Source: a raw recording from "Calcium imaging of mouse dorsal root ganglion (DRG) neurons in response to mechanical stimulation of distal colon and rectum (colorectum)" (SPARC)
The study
The authors remove mouse colorectum with its spinal nerves and DRGs still attached, keep them in warm Krebs solution (32–34°C), and image whole ganglia while applying mechanical, then chemical, stimuli to the colorectum, to characterize its sensory neurons and locate them across DRG levels.

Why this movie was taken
It is one of many routine recordings, not chosen for what it shows, so it may be uneventful. T12 DRG, female, 18.2 weeks, saline group. The stimulus, read from the file name, is mucosal shear (fluid flow along the colorectal lining); onset times are not recorded. VGLUT2 neurons express GCaMP6f (brighter when calcium rises); only a small share serve the colon. Widefield. Top: fluorescence, reduced in size. Bottom: same field, aligned, each spot's rise over baseline relative to its surroundings (black none, white 4%), lightly smoothed; whole-field changes are hidden, and movement, focus shifts, debris or dust can light it up. 175 frames, about 35 s (timed from this mouse's other recordings), one frame in 12 kept, so brief events can be missed. Scale unknown.

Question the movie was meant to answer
Do any neurons in this ganglion change calcium during the recording, and if so, where and when?

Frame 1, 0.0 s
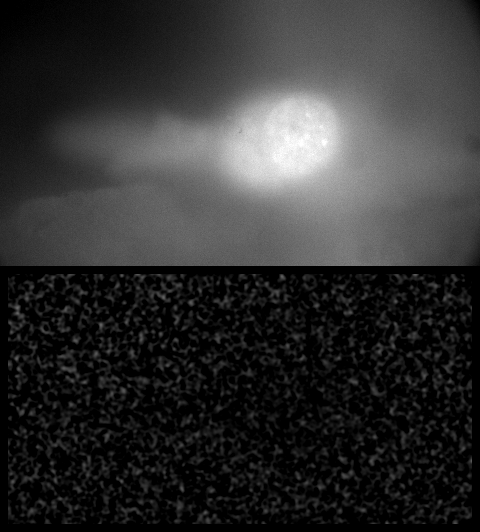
The T12 dorsal root ganglion holds the cell bodies of sensory neurons, each of which sends one axon branch to the periphery and one to the spinal cord. Here the ganglion is the bright oval, and a dimmer, out-of-focus band leaving one end is probably its attached nerve or root. VGLUT2 neurons, which include most glutamatergic afferents, carry GCaMP6f, so the packed somata make the ganglion far brighter than the tissue around it. A few somata stand out in the sharper part of the ganglion, away from the band; they may hold more sensor, more resting calcium or simply lie in focus, so their brightness alone does not show firing.

In colonic afferents, shear on the mucosa can open mechanically gated channels in the endings, directly or through signals from the epithelium. Spikes then travel to the ganglion, where those invading a soma open voltage-gated calcium channels and brighten GCaMP6f. Only a small share of T12 neurons serve the colon, so a response would probably be one or a few cells.

For now the ganglion appears to be at baseline: the rise map holds only fine speckle, weakest over the bright ganglion, as expected of camera noise, and no soma-sized spot. Whether shear has begun is unknown.

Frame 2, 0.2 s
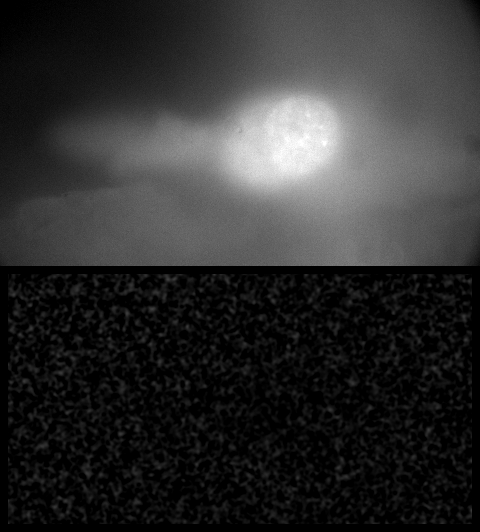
No neuron shows a detectable calcium rise over these 0.2 s, so the ganglion still appears to be at baseline. The rise map holds only faint, reshuffled speckle, with no soma-sized spot inside the ganglion, and the somata that stood out earlier keep their contrast.

GCaMP6f in other neurons brightens within tens to a couple of hundred milliseconds of spiking, so a strong burst starting early in this interval could already have begun to show. Silence here therefore argues against strong firing in the visible, in-focus somata, but not against a few isolated spikes or activity in deeper cells, whose small signals would be diluted by out-of-focus light from their neighbours. It cannot tell us whether shear has started.

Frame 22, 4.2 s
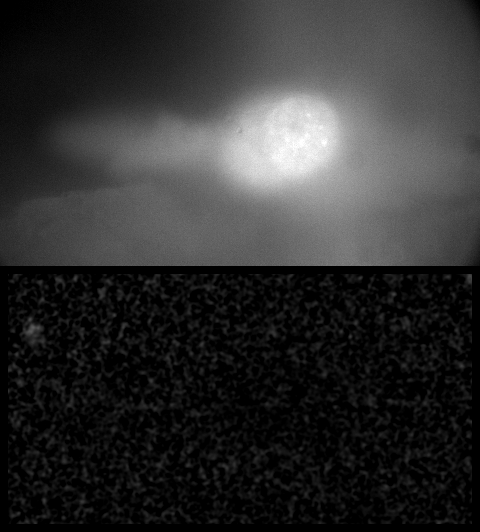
The ganglion's neurons still appear to be at baseline over these 4 s: no soma-sized rise forms inside the ganglion, where the map stays at its speckle level, and the bright somata keep their contrast.

The one new signal, a faint patch that emerges at 4.0 s and strengthens by 4.2 s, lies in the dark area beyond the far end of the nerve-like band, away from the ganglion. Sensory somata are not expected there, and an axon volley should brighten a stretch of nerve rather than an isolated patch outside it. Because that area is so dim, a small amount of drifting material or tissue movement could produce the rise, and this is the likelier explanation.

GCaMP6f signals from a train that started in this interval and continued would normally build up over this long, so strong, lasting new firing in the focused cells is unlikely; brief bursts between kept frames, weak firing, deep responders or firing already steady at the start remain possible. Either shear has not begun or it has not visibly recruited these cells.

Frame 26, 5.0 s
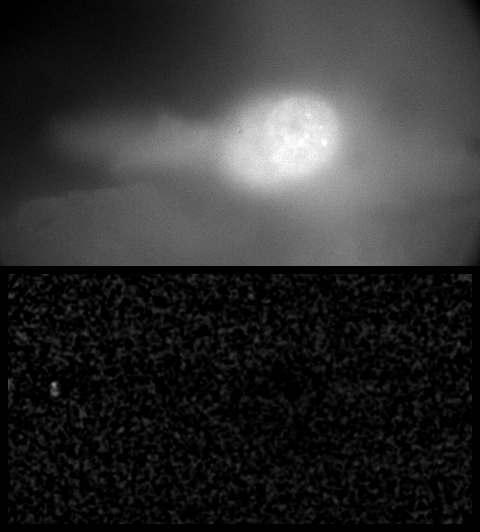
The ganglion's neurons remain without a detectable calcium response: no soma-sized rise forms within the ganglion, and its bright somata keep their pattern, so there is still no sign that shear has recruited the in-focus cells.

The changes again lie outside the ganglion, and they move. The patch in the dark area beyond the nerve-like band shifts toward the level of the band between 4.2 and 4.4 s, then sinks into the noise by 4.6 s. At 4.8 s a compact spot appears at the edge of the field, level with the band, and at 5.0 s a spot of similar brightness sits on the band's far end, where a speck also shows in the fluorescence.

Calcium in a stray soma would stay where the cell is, and a spike volley would light a length of nerve. A spot at the field's edge followed 0.2 s later by one on the band therefore fits a particle carried across the bath better than neuronal calcium. If it is one particle, it should be farther along in the next frames.

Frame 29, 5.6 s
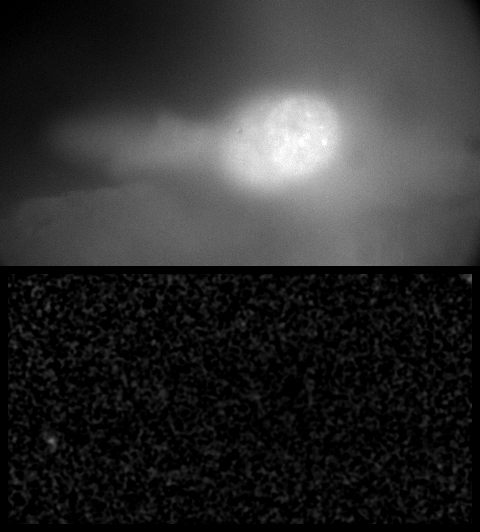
The ganglion's neurons still show no detectable calcium rise. The rise map over the ganglion stays at its speckle level, and the bright somata keep their contrast.

The spot on the nerve-like band now behaves as a moving particle rather than as a neuron. It does not stay and fade: at 5.2 s a fainter spot lies farther along the band, at 5.4 s another lies just beside the band, and at 5.6 s a brighter one stands in the dark gap between the band and the neighbouring tissue. These positions follow on from one another as a single curved path, and the changing brightness fits a particle passing in and out of focus. In cortical neurons GCaMP6f loses half its signal in roughly 140 to 350 ms (PMC4177405), so fading alone would not have excluded a brief axonal transient, but the travel off the nerve does make one unlikely.

Shear therefore still has no visible neuronal correlate here, whether or not the flow has begun.

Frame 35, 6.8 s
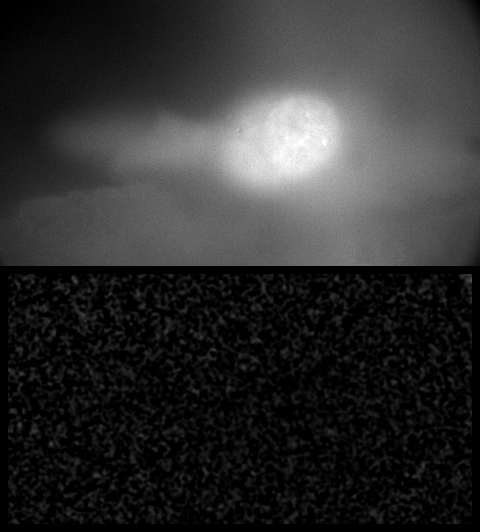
The ganglion's neurons remain at their apparent baseline: over these 1.2 s no soma-sized rise forms anywhere in the ganglion, and the bright somata keep their pattern.

The spot in the dark gap beside the nerve-like band has left by 5.8 s; the faint trace still seen there in the map comes from its smoothing over time, and nothing distinct replaces it. A signal lasting a single sampled moment, off the nerve and with no partner in the ganglion, fits passing material best.

With the map quiet from 6.0 to 6.8 s, no strong firing that began in this interval and continued is visible in the focused cells. If shear is already on, any colonic afferents here are either not recruited, firing too sparsely to detect, too deep to resolve, or were already firing at a constant rate; if it is not, this is simply resting activity.

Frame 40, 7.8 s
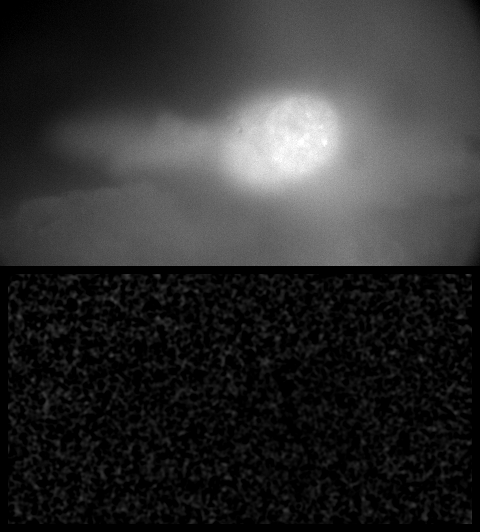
The ganglion's neurons stay at their apparent baseline through this second. No soma-sized rise forms over the ganglion, and the bright somata keep their pattern.

The area outside the ganglion is now quiet as well. The earlier spots do not return, and the slight thickening of the speckle near the far end of the nerve-like band at 7.8 s is too close to the usual flicker to count as a signal.

The map has now held at its noise level since about 6.0 s. An afferent that started to fire steadily in the focused layer would probably have built up visible calcium over that time, so the silence argues further against newly sustained recruitment there. It still cannot separate shear that has not begun from shear that evokes only sparse spikes or acts on deeper cells.

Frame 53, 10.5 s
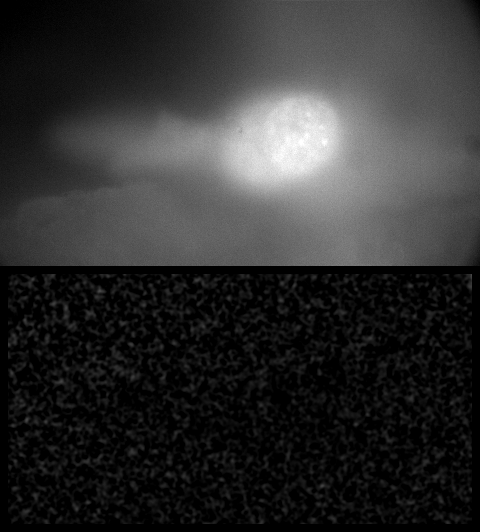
The ganglion's neurons stay at their apparent baseline for another 2.7 s. No soma-sized rise appears over the ganglion, the bright somata keep the same pattern, and the drifting spots seen earlier outside it do not return. The slightly denser speckle along the nerve-like band at 10.5 s is no stronger than the usual flicker, so it is not evidence of an axon volley.

The quiet spell now lasts about 4.5 s, long enough that an afferent that began to discharge steadily in the focused layer should probably have shown. In other studies, colonic mucosal afferents answer light stroking with only a brief burst (PMC6288476), and colorectal afferents near threshold fire only a few spikes to stimuli lasting seconds (PMC6513768), so a weak response to shear could fall between the sampled moments or below the noise. Shear that has not started, or that acts on deeper cells or on neurons in other ganglia, would look the same.

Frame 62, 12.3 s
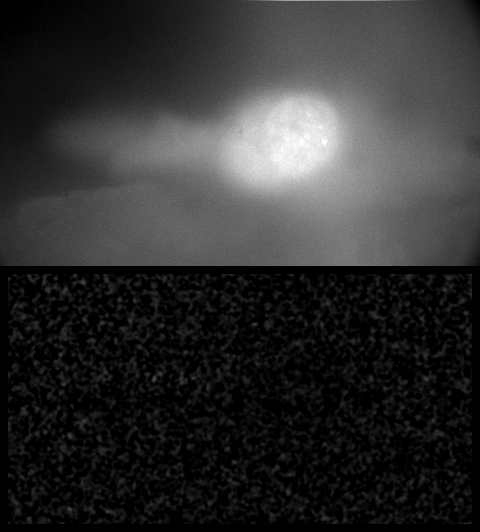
The ganglion's neurons show no detectable calcium rise over these 1.8 s. The map over the ganglion stays at its speckle level, and the same somata stand out. A few slightly brighter specks on the nerve-like band at 12.3 s are no larger than the usual flicker and do not trace a stretch of axons, so they are not evidence of a volley.

A thin strip grows gradually along the field's border from about 10.5 s, probably from realigning a preparation that is drifting very slowly; the drift is under 1% of the ganglion's length. Flow through the colorectum could tug on the attached nerves and ganglion, but so could bath flow or slow settling, so this cannot mark the start of shear. If shear has begun, it has still not visibly recruited the focused cells.

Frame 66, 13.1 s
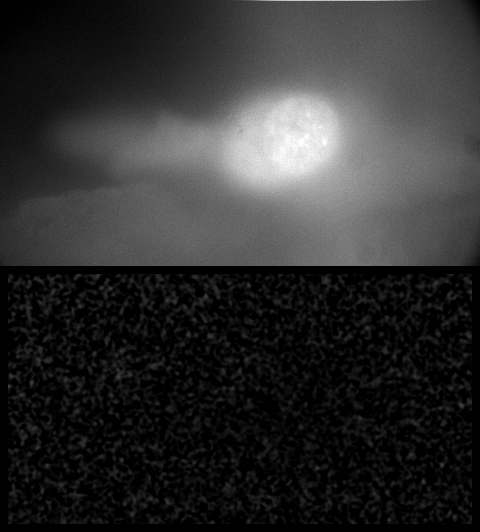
The ganglion's neurons stay at their apparent baseline for another 0.8 s. No soma-sized rise forms over the ganglion, where the map remains at its weakest speckle, and the same somata stand out. One of the faint specks on the nerve-like band at 12.3 s may linger to 12.5 s, but it is lost in the flicker by 12.7 s and never spreads along the band, so it still gives no evidence of an axon volley.

Material in the bath does pass over the ganglion: a small dark particle creeps across it, dimming by a few percent whatever lies beneath it, so a change that moves should not be read as a cell. The strip at the field's border keeps widening, which fits slow drift, and with no local calcium rise any tug on the ganglion or its nerve has not visibly excited the focused cells. About 7 s of quiet now argues against steady firing that began there, but not against sparse spikes or deeper responders.

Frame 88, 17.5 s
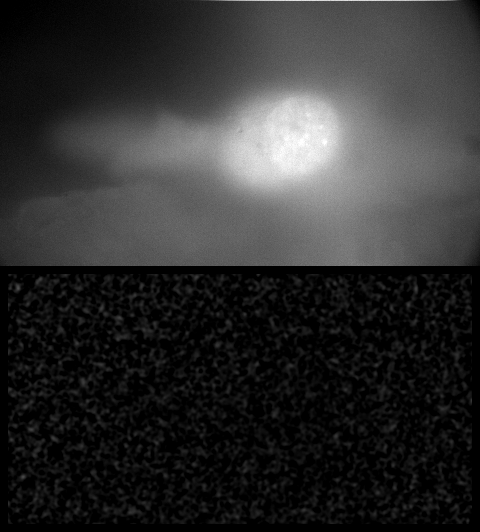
A neuron in the focused part of the ganglion probably fires twice in this interval, giving the recording's first candidate calcium responses. A compact, roughly soma-sized rise appears at 14.1 s near the ganglion's margin, on the side facing away from the neighbouring tissue. It is absent at 13.9 s, reaches about 1.8% above its surroundings at 14.7 to 14.9 s and sinks into the noise by about 15.7 s. Staying up for about a second, longer than one GCaMP6f decay, it fits several spikes opening somatic calcium channels, followed by calcium clearance. At 17.1 s the same spot rises again, more weakly (about 1.6% in one sampled moment), and has lost most of that by 17.5 s.

Both rises stay in place, at the same spot among sensory somata, whereas the earlier spots outside the ganglion moved. The dark particle crossing the ganglion dims what it covers and follows a path several soma widths away. The other bright somata do not change, as movement or refocusing would probably make them do. Repetition at one fixed place therefore favours a neuron, although the signal is small.

A shear-sensitive afferent could look like this; in other mouse work colonic mucosal afferents are silent at rest and answer light stroking with a brief burst (PMC6288476). Spontaneous firing, or a T12 neuron serving another tissue, would look the same. The rest of the ganglion stays at baseline to 17.5 s.

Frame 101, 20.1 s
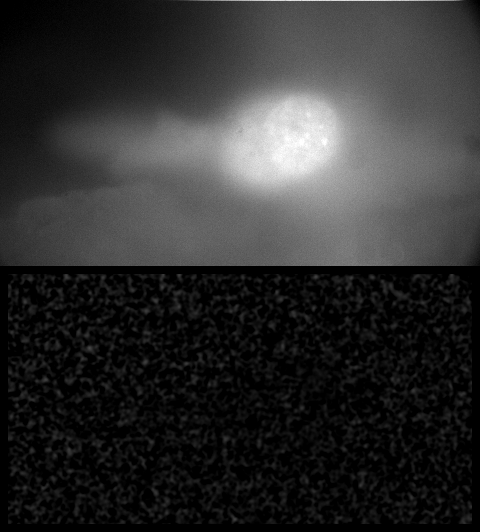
The neuron near the margin that probably fired at 14.1 and 17.1 s returns to its baseline: its second rise lingers faintly to about 18.5 s and is gone by 19 s, as calcium is cleared, perhaps with a spike or two still adding to it around 17.9 s. No other soma-sized spot forms in the ganglion, the bright somata keep their pattern, and the nerve-like band shows no sign of an axon volley.

The second event was weaker and shorter than the first and did not grow into repetitive firing. An afferent adapting to a continuing stimulus would behave this way, but so would a neuron with occasional spontaneous spikes, and without the shear timing the two cannot be told apart. A few isolated spikes in other cells could still be hidden in the noise or fall between the sampled moments.

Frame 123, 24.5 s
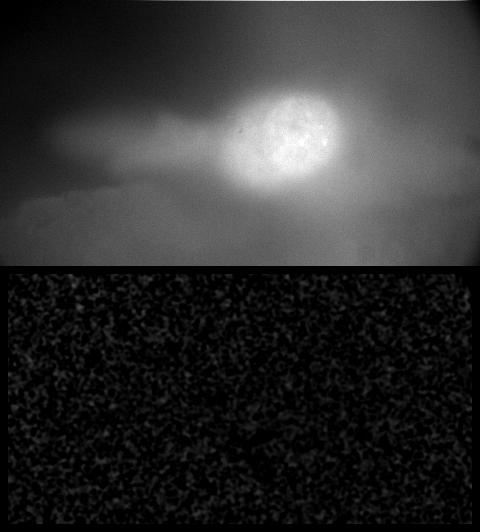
The ganglion's neurons show no detectable calcium rise over these 4.4 s. No soma-sized spot forms among them; at the margin where one cell probably fired at 14.1 and 17.1 s, the trace near 21.7 s is no stronger than noise. The bright somata keep their pattern. A few brighter specks in the dark area away from the ganglion, at 22.3 and 24.5 s, barely exceed the flicker and do not persist.

That cell has now gone about 7 s without a clear further event. Strong, steady firing driven by continuing shear is therefore unlikely in it, which leaves two brief responses to a stimulus of unknown timing or occasional spontaneous firing. The silence cannot distinguish an afferent that has adapted from one that shear never reached, and sparse spikes or deeper cells could still escape detection.

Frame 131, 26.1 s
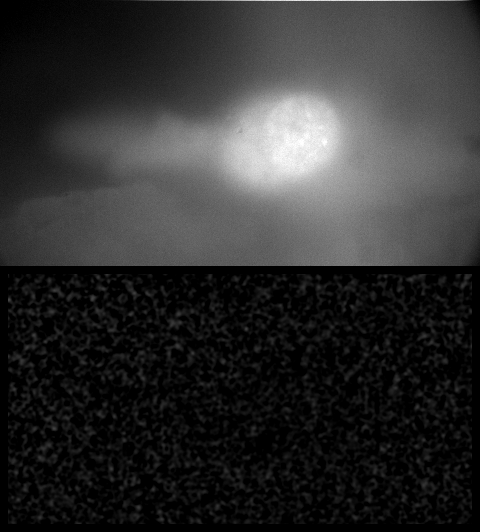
The ganglion's neurons stay at their apparent baseline for another 1.6 s. No soma-sized rise forms among them, including at the margin where one cell probably fired at 14.1 and 17.1 s, and the same somata stand out. The nerve-like band shows no axon volley, and the brighter speck in the dark area at 24.5 s does not persist.

That cell has now been without a clear event for about 9 s after two within 3 s. Calcium from brief bursts should have been cleared long before now, so this quiet says little about whether those bursts were real, but it shows they were not the start of regular firing. Any shear acting now is not driving strong, sustained new firing in the focused cells; sparse spikes or deeper responders could still go undetected.

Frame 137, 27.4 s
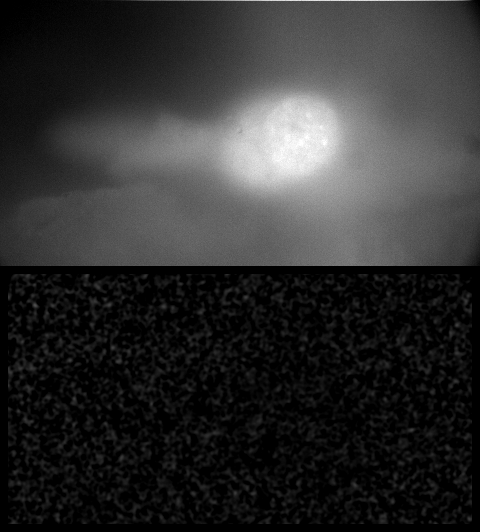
The ganglion's neurons remain at their apparent baseline for another 1.3 s. No soma-sized rise forms among them, including at the margin where one cell probably fired at 14.1 and 17.1 s. The nerve-like band and the dark tissue around it show only reshuffled speckle, with no sign of an axon volley or of the spots that drifted there earlier.

The focused somata keep nearly the same contrast as when that cell brightened, so a similar response should still have been detectable had it fallen on a sampled moment. Its absence supports the earlier reading that no focused cell has begun to fire strongly and steadily. Whether shear is acting now is still unknown, and isolated spikes or deeper colonic afferents could go undetected.

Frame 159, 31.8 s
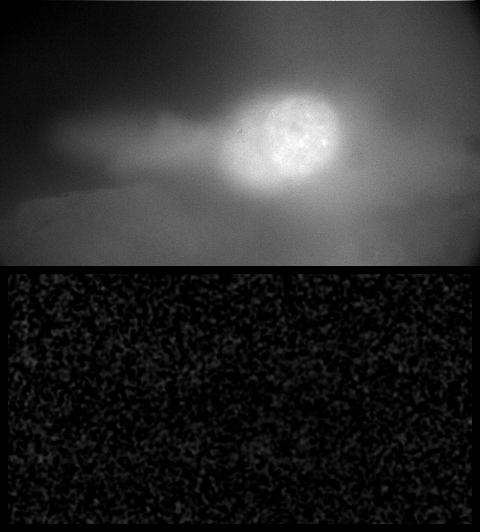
The ganglion's neurons stay at their apparent baseline for another 4.4 s. No soma-sized rise forms among them, the cell near the margin that probably fired at 14.1 and 17.1 s shows no further event, and the nerve-like band shows no axon volley. From about 30 s the whole field dims by 1 to 2%, tissue outside the ganglion at least as much as the somata, so this is the lighting or a small shift rather than falling calcium. The largest changes in the map are only reshuffled speckle in the dark area and dim band away from the ganglion.

Such silence would be unsurprising even if shear is on. In other mouse studies, afferents tuned to light mucosal stroking make up about 4% of mechanosensitive afferents in the splanchnic pathway, which feeds thoracolumbar ganglia such as T12, against about 25% in the pelvic pathway to lumbosacral ganglia (PMC6288476). This ganglion may therefore hold few or no shear-sensitive cells in focus, though sparse spikes, deeper responders or an absent stimulus would look the same.

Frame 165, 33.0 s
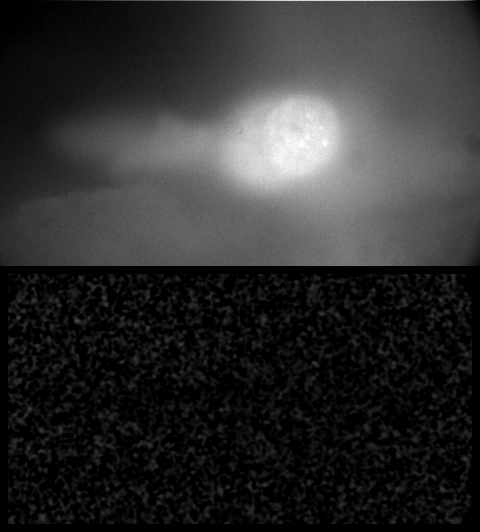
The ganglion's neurons stay at their apparent baseline for another 1.2 s. No soma-sized rise forms among them, including at the margin where one cell probably fired at 14.1 and 17.1 s, and the nerve-like band shows no axon volley.

The map shows only rises over each spot's own baseline, so a neuron already firing steadily when the recording began could have its raised calcium counted as baseline and stay invisible. The quiet therefore argues against strong firing that starts or increases in the focused cells, not against constant activity.

With about 2 s left, the two brief rises in that one cell remain the only candidate response. They cannot be tied to shear without the stimulus timing.

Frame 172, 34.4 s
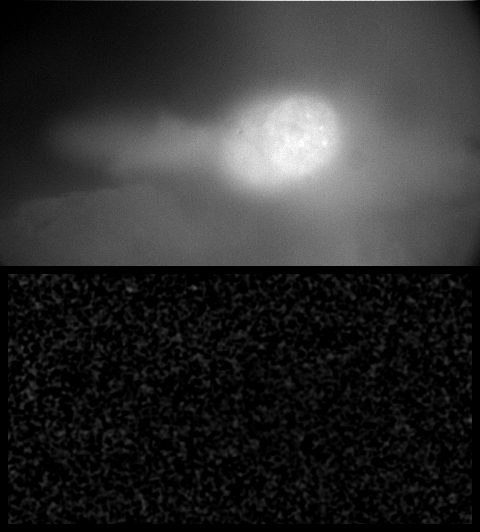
The ganglion's neurons remain at their apparent baseline. From 33.0 to 34.4 s no soma-sized rise forms among them and the nerve-like band shows no axon volley. The slightly brighter specks in the dark area away from the ganglion stay within the usual flicker.

For the movie's question, the only candidate so far is the cell near the margin, which rose at 14.1 and again at 17.1 s. Its return at the same place makes firing probable, while the small size of both rises and about 16 s without another clear one keep the confidence moderate. No focused cell shows a strong, lasting calcium increase, so if shear was applied, it did not visibly recruit sustained firing there. Brief bursts between kept frames, sparse spikes, deeper responders and constant activity absorbed into the baseline remain possible.

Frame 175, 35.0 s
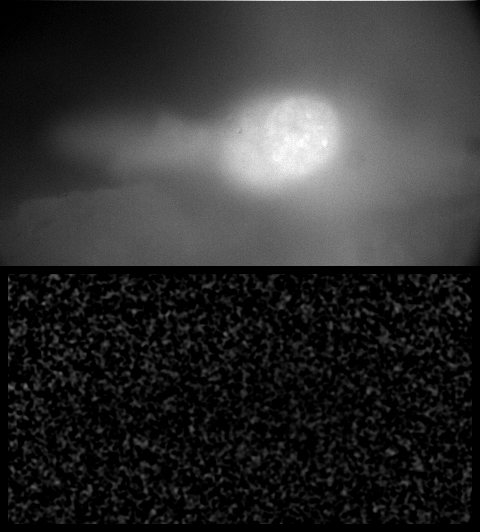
The ganglion's neurons stay at their apparent baseline for the last 0.6 s. No soma-sized rise forms among them, including at the margin where one cell probably fired at 14.1 and 17.1 s.

The speckle strengthens abruptly at 35.0 s, but it does so across the whole field, including dark areas away from the ganglion, and stays fine-grained. Calcium entry would pick out somata or a stretch of nerve, so this is noise, probably because fewer frames are averaged at the end of the recording.

The answer to the movie's question is unchanged: one neuron with two brief rises, and no visible sustained recruitment in the focused layer. Without the shear timing, those rises cannot be called a colonic response, and the quiet elsewhere cannot be called insensitivity to shear.

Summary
The T12 ganglion houses sensory neurons whose peripheral axons carry signals from the body, a few of them from the colon. Shear that excites a colonic ending would send spikes to its soma, where calcium entry brightens GCaMP6f. Over 35 s nearly all of the ganglion stayed at its apparent baseline, with the same few bright somata standing out throughout. One neuron near the ganglion's margin, on the side facing away from the neighbouring tissue, probably fired twice: a rise of about 1.8% over its surroundings began at 14.1 s, peaked at 14.7 to 14.9 s and was gone by about 15.7 s, and a weaker one at the same place began near 17.1 s and faded by about 18.5 s. No clear third rise, no sustained rise and no axon volley followed. From 4.0 to 5.6 s, short-lived spots moved past the far end of the nerve-like band and through the dark areas around it, as drifting material would, and a small dark particle crept across the ganglion, well away from the responding cell during its two rises. From about 10.5 s a strip at the field's border grew slowly, a drift of under 1% of the ganglion's length. The stronger fine speckle at 0.0 and 35.0 s spans the whole field, so it is noise.

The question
Largely answered for the focused cells. One neuron near the margin probably raised its calcium twice, at about 14.1 to 15.5 s and 17.1 to 18.5 s. The two rises are the largest local changes anywhere in the ganglion and share one fixed place, which argues against a passing particle. They are small, below the 3% jump that an earlier study of lumbosacral ganglia required (PMC6513768), so confidence is moderate. No other in-focus cell showed a detectable rise. This argues against strong firing that began and lasted in focused cells, but not against sparse spikes, deeper responders, brief bursts between kept frames or constant activity counted as baseline. Without the shear timing, nothing here can be attributed to, or called insensitive to, the stimulus.

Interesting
1. One cell probably fired twice within about 3 s, the second time more weakly. It could be a rapidly adapting afferent or a spontaneously active neuron. Colonic mucosal afferents fire brief bursts to light stroking but are rare in the splanchnic pathway (PMC6288476), so a colonic identity is only a guess. Examine every frame of the raw recording there, then repeat timed shear with no-flow controls and retrograde labelling from the colon.

2. A few somata stay brighter than their neighbours without visible transients. They may express more sensor, hold more resting calcium, fire constantly or lie in better focus. The persistent pattern is clear; its cause is not. A focal stack, a calcium-insensitive reference label and lidocaine on the nerve could separate these; in another study lidocaine revealed the true calcium baseline of spontaneously active DRG neurons (PMC11017743).

3. Another shear recording of this ganglion, with different cells in focus, shows one soma rising by 2 to 3% for about 8 s, far longer than either rise here. Both cells may be neurons that adapt at different rates, but neither recording gives the stimulus time. Aligning both to a recorded flow signal, and imaging both layers in each trial, would show whether the difference lies in the cells or in the stimulus.

